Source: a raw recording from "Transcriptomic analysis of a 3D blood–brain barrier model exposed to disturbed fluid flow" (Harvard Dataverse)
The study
The authors build a bifurcating channel in a collagen-based hydrogel, lined with human hCMEC/D3 brain endothelial cells and surrounded by smooth muscle cells and astrocytes. They expose it to flow for 24 h and ask how flow regime affects endothelial gene expression and barrier function, including the role of the proteoglycan lumican.

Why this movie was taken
It is one of a set of permeability recordings, one per stage position. Condition, inferred from the file name: endothelial lumican siRNA knockdown, probably with lumican added to the surrounding gel (dose not in file). The assay is also inferred: the live vessel is perfused with 4 kDa FITC-dextran at 10 µL/min. Grey is widefield dextran fluorescence; cells are unlabelled. Nominal lumen diameter 944 µm. 21 frames, about 30 s apart, 0 to 600 s; 4.88 µm per pixel, field 3.3 mm wide; fixed contrast, gamma 0.8. Unknown: delay from dye start to first frame, which vessel, flow direction, and whether the region had disturbed or fully developed flow. Widefield light mixes depths. Frames are not registered, so any whole-field shift is likely device or stage movement. Brightness cannot be compared between movies.

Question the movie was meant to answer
How does tracer fluorescence inside and outside the lumen behave over about 10 min in this condition?

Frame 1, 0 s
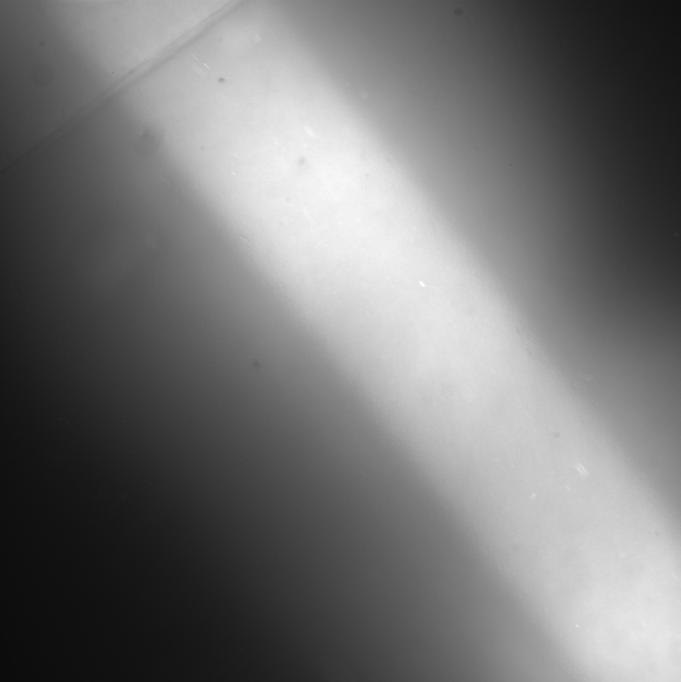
The system is a living model of a brain vessel: hCMEC/D3 endothelial cells line a channel through collagen, with smooth muscle cells and astrocytes in the gel around it. In brain endothelium, tight junctions seal the clefts between cells and transcytosis is low, so a small inert sugar such as 4 kDa dextran should cross slowly, mostly between cells. Once across, it diffuses through the matrix. Lumican is a collagen-binding proteoglycan. Here the endothelium's own supply has probably been silenced while lumican is added to the gel, so the assay asks how well this lining holds back tracer when lumican comes from the matrix.

The lumen is already full of dextran, a bright band about 0.83 mm wide between its edges, somewhat narrower than the nominal 944 µm. Short bright streaks along its axis are probably particles carried by flow. Signal also reaches well into the gel on both sides: it is already about 60% of the lumen's level 100 µm outside the walls and about 40% at 400 µm, so this is not a clean pre-leak baseline. Some dextran may have crossed before recording, but out-of-focus lumen light must contribute too. A separate glow beyond one wall could be a neighbouring branch or tracer-rich gel. The unlabelled junctions cannot be seen, so barrier function must be judged from how the gel signal changes.

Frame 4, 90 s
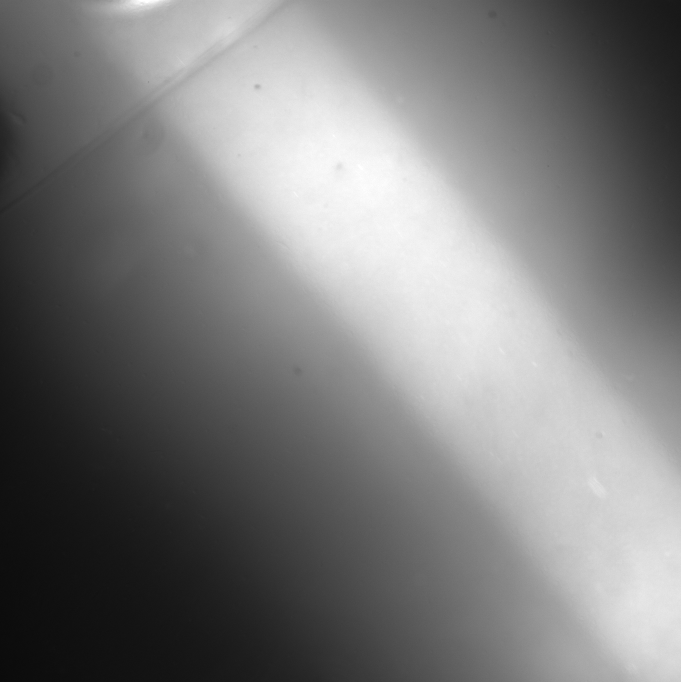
The vessel is still being perfused, and dextran fluorescence rises much more in the gel than in the lumen, which gains only 2–3%. Axial streaks lie in new places at 30 and 60 s, and an elongated body lies along the axis at 90 s, as expected for particles carried by flow. Many streaks are 40–65 µm long in an 80 ms exposure, so those particles travel at several hundred µm/s, as 10 µL/min in a channel this size would produce. The visible fluid should turn over in about 15 s, so a lumen still brightening suggests that the incoming tracer had not yet reached a steady concentration.

Followed beside the same marks, allowing for the device's drift of about 170–205 µm, the gel 100 µm outside both walls climbs from roughly 63% to 66% of the lumen's level. Some dextran is probably crossing the endothelium, likely between cells, and diffusing outward. However, 4 kDa dextran should spread only about 100–200 µm in 90 s, and gel 400 µm out brightens at least as much. Brighter lumen light is too small a change to explain that, so tracer that leaked earlier, or lies above or below the vessel, may contribute. The glow grades smoothly from the wall, with no focal plume that would mark a large breach. Lumen width holds, so distension does not explain the change.

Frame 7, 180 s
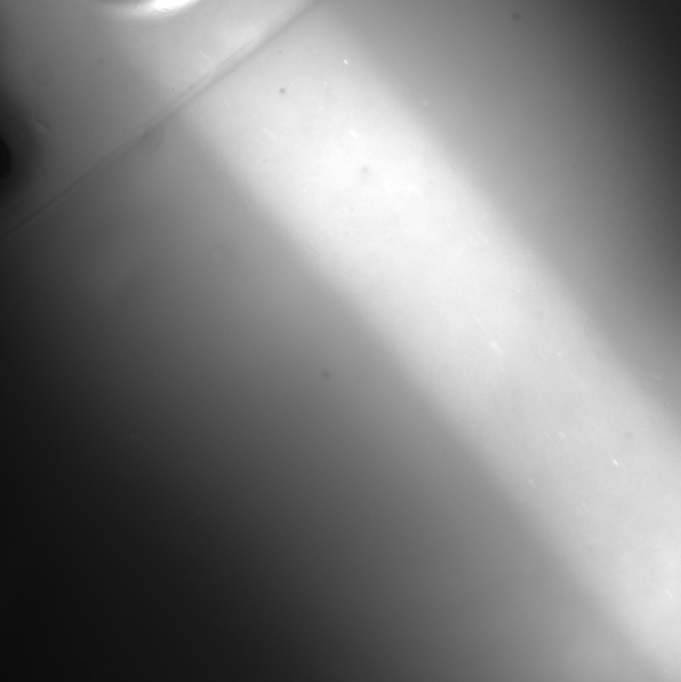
The vessel is still carrying tracer, but its lumen has nearly stopped brightening, so the dextran supply is probably close to a steady concentration. Fresh streaks aligned with the axis show that flow continues. With supply levelling off, a continuing rise in the gel is better evidence of leakage.

The gel does keep rising, and on both sides. Followed beside the same fixed marks, gel 100 µm outside each wall brightens by about 4–5%, from roughly 66% to 68% of the lumen's level, and gel farther out brightens by more. Slow paracellular passage followed by diffusion through collagen fits the rise near the walls. The device has drifted another 125–145 µm and turned slightly, carrying the two sides through uneven illumination, so the exact amounts are uncertain; the similar rise on the two sides gives no reason to call one wall leakier.

The endothelial lining still shows no spreading jet from a single point, and the lumen edge stays distinct at similar width. This argues against a large tear or detachment, but cannot rule out diffuse junctional leakage or say whether matrix lumican is compensating for the knockdown.

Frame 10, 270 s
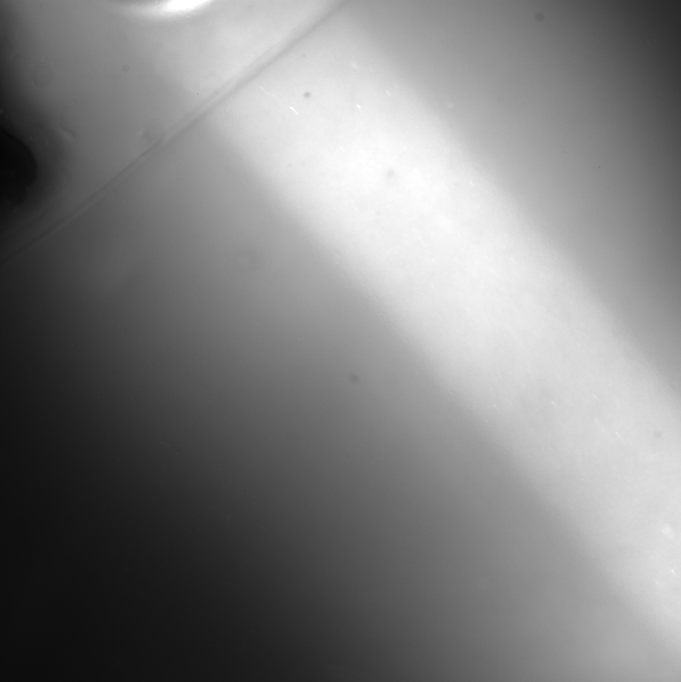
The lumen now holds a near-steady dextran level while perfusion continues, shown by fresh axial streaks at new places, yet the gel around the vessel is still gaining signal. Followed beside fixed marks through 115–140 µm more drift and a slight turn, gel 100 µm outside both walls rises by about 2% of the lumen's level. The rise is similar on the two sides, which weakens any idea of a one-sided leak.

With the lumen steady, brighter supply cannot explain this, so tracer is probably still accumulating outside the lining. How leaky that makes the endothelium is harder to say. If permeability were about 10⁻⁶ cm/s, 90 s of crossing would deliver only as much dextran as a 1 µm layer of lumen fluid, spread by diffusion to well below 1% of lumen concentration. The rise seen here is larger, closer to what a lining about ten times leakier would allow, but it also includes tracer above and below the focal plane and the effect of moving through uneven light.

The lining still shows no local plume or change in lumen width, so rapid barrier failure looks unlikely here, while the effect of lumican remains unresolved.

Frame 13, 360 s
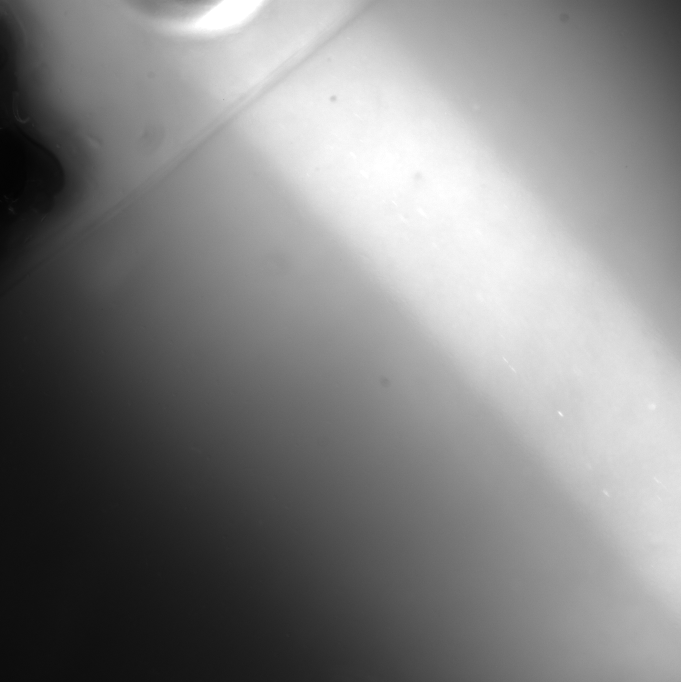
Lumen fluorescence stays almost level while the gel goes on brightening. Particle streaks appear at new places along the vessel's axis, so perfusion persists. Beside fixed gel marks, which drifted another 115–150 µm, gel 100 µm outside both walls gains about 2–2.5% of the lumen's level, and gel 400 µm out gains about 3%.

Under constant supply, dextran crossing between cells spreads into an ever wider layer of collagen, so concentration at the wall should climb roughly with the square root of time. A fairly leaky lining, near 10⁻⁵ cm/s, might add 2–3% of lumen concentration there in these 90 s, close to the rise seen. That leakiness would not be unusual in such models: a 10 kDa dextran crossed the endothelium of one human brain microfluidic model at about 1.5 × 10⁻⁵ cm/s [PMC6584314]. But leakage from the wall alone should not raise distant gel as much as near gel, so the match is only rough.

On the lower-left the far darkness stays fixed while the gel moves, so the long fade there partly reflects illumination rather than a dextran gradient. On the upper-right the darkness shrinks. The lining still shows no focal plume and the lumen keeps its width, so I see no sign of abrupt junctional failure; whether matrix lumican helps remains untested here.

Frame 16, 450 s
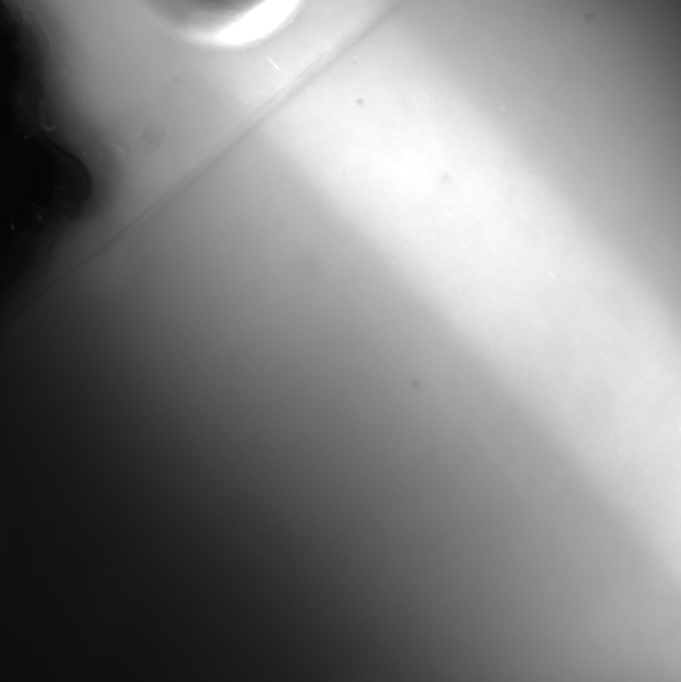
The vessel stays perfused with a steady lumen, while tracer signal in the gel continues to climb. Faint streaks still appear at new places along the lumen, while specks overlying the same stretch keep their positions relative to the gel marks, so the streaks are probably particles carried by flow. One now lies beyond the straight boundary crossing the vessel, aligned with the axis, suggesting that the perfused path continues beneath that boundary. Their brief appearance does not reveal flow direction.

Lumen fluorescence holds nearly level. After about 120–150 µm more drift, gel 100 µm outside both walls has gained another 2–2.5% of the lumen's level. Dextran entering steadily since the start could now have spread some 300 µm, and a permeability near 10⁻⁶ cm/s would add only about 0.2% at the wall in this interval. The observed gain is about ten times that, so slow leakage at that rate cannot account for it alone; a leakier lining, out-of-plane tracer or uneven light must contribute. The lining still shows no plume or widening, which argues against sudden failure but leaves lumican's effect open.

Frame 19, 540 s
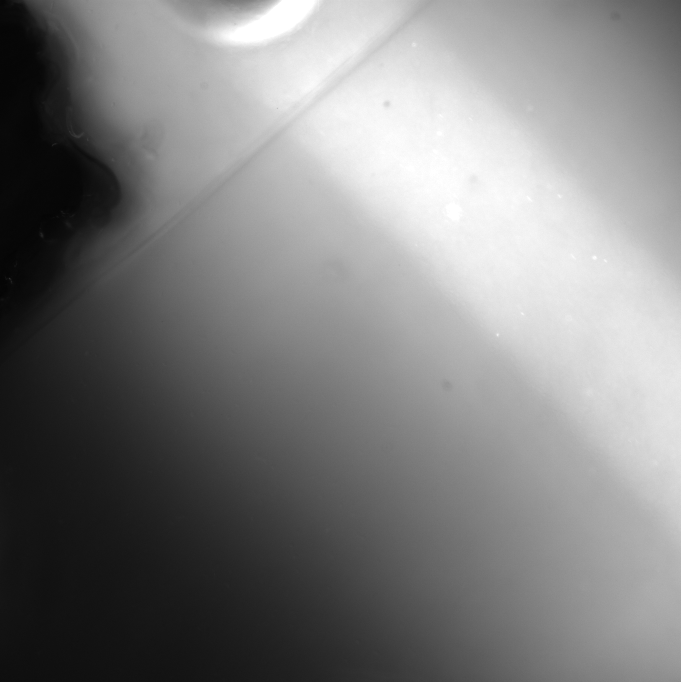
The vessel is still perfused, with a level lumen that carries more visible particles than at 450 s, though no more than in some earlier frames. Bright specks, some streaked along the axis and others nearly round, change position relative to the gel marks. The rounder ones may be moving slowly near a wall.

A blurred round body about 80 µm across now lies in the lumen. Similar bright patches appeared nearby in the preceding minute, but I cannot tell whether they are one object. If so, it advanced only a few µm/s, far below the roughly 240 µm/s mean expected at 10 µL/min, so it would have to be creeping along the lining. It could be aggregated tracer, debris or shed cells; without a cell label, it is not evidence of endothelial detachment.

After another 130–155 µm of drift, gel 100 µm outside both walls has gained a further 2% of the lumen's level. The lumen itself dims very slightly, so the gain is not a general brightening. The lining shows no plume beside the particles and the lumen keeps its width. Slow, spread-out leakage between cells fits better than a sudden breach.

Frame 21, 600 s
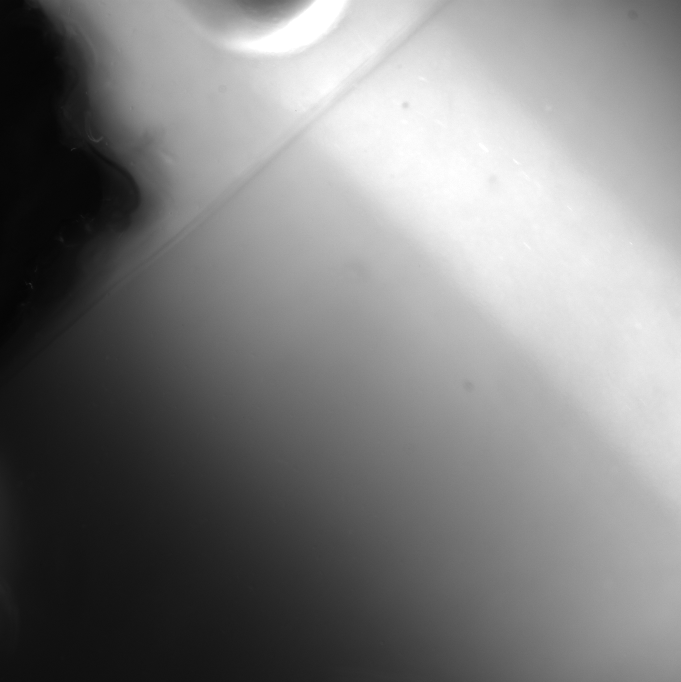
The vessel ends the recording still perfused: fresh axial streaks appear in both new frames, while lumen fluorescence holds nearly level. The 80 µm body and rounder specks from 540 s are no longer recognisable 30 s later. A fainter patch lies about 0.6 mm away along the lumen, but I cannot tell whether it is the same object. A body creeping at a few µm/s should have stayed in place, so my slow-creep idea now looks less likely; it was probably carried off by the flow, although sinking out of focus is possible.

After about 90–105 µm more drift, gel beside both walls has gained another 1–2% of the lumen's level, and the lining shows no plume or widening. A faint glow entering at the far gel edge lies over 2 mm from the lumen, beyond the roughly 350 µm dextran should diffuse in 10 min, so it is not fresh leakage from this vessel.

Overall, the lumen brightened early and then levelled off, but the gel kept brightening: 100 µm outside the walls it rose from about 63% to 78% of the lumen's level, with most of that gain after 180 s. This fits continuing diffuse leakage without a sudden breach, but it neither gives a permeability nor shows whether matrix lumican compensates for the knockdown.

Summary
A brain-endothelial lining holds perfused dextran inside a channel. What crosses, probably between cells, diffuses through collagen. At 0 s the lumen was already full and the gel already glowed, so the recording has no baseline. The lumen brightened by only 2–3% between 0 and 180 s, then stayed near a plateau to 600 s. Moving particles, many drawn out into axial streaks, show that perfusion continued.

The gel behaved differently. Followed beside the same marks, it brightened on both sides in nearly every 30 s step. Gel 100 µm outside the walls rose from about 63% to 78% of the lumen's level, and gel 400 µm out from about 40% to 62%. Only about a third of the near-wall gain came by 180 s; the rest accumulated steadily. Uneven illumination cannot easily explain it all: on the upper-right, gel brightened while drifting toward the field edge, where the neighbouring lumen dimmed slightly. The lower-left is weaker evidence, because its gel drifted toward better light. No plume or widening marked a tear.

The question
Largely answered for behaviour, not for permeability. Lumen fluorescence rises slightly (0 to 180 s) and then levels off (360, 450, 600 s), while gel fluorescence keeps rising: compare 0, 180 and 600 s beside the same marks. Out-of-focus lumen light alone should grow only in proportion to the lumen, so tracer probably accumulated outside it, although some could lie above or below the vessel. Another position recorded under this condition (position 1), which hardly moved, shows a similar steady gain, so drift is not needed to produce it; position 2 shows no clear net gain. This is consistent with a leaky lining, without a focal breach. The drift of about 0.9–1.0 mm with a 5° turn, mixed depths and missing baseline prevent a reliable permeability value. Without matched controls, the movie cannot show whether lumican knockdown raises leakage or added matrix lumican restores the barrier.

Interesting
1. The gel brightens over a wide zone, by at least as much at 400 µm as beside the wall, although 10 min of diffusion should carry dextran only about 350–400 µm (4 kDa dextran diffuses at 135 µm²/s in solution and slightly slower in collagen [PMC3842966]). Pressure-driven flow through the collagen, earlier leakage, out-of-plane tracer or uneven light could explain it. Confidence: moderate for the breadth, low for the cause. Test: registered confocal stacks from before dye arrival, at several pressures and with a larger dextran.

2. Gel just beyond the straight boundary crossing the vessel changes from slightly dimmer than gel on the near side (180 s) to slightly brighter (540 to 600 s). Tracer may enter there around the vessel's end, bypassing the endothelium, but stray light from a very bright curved object nearby could also contribute. Confidence: moderate for the change, low for a bypass. Test: image that junction from first dye entry, with a cell-free channel and a sealed inlet as controls.

3. The lumen carries particles, and a blurred 80 µm body was visible at 540 s but not recognisable 30 s later. It could be shed endothelium, debris or tracer aggregate. Confidence: high for moving particles, low for identity. Test: label endothelial nuclei and membranes, filter the dye and examine the effluent.

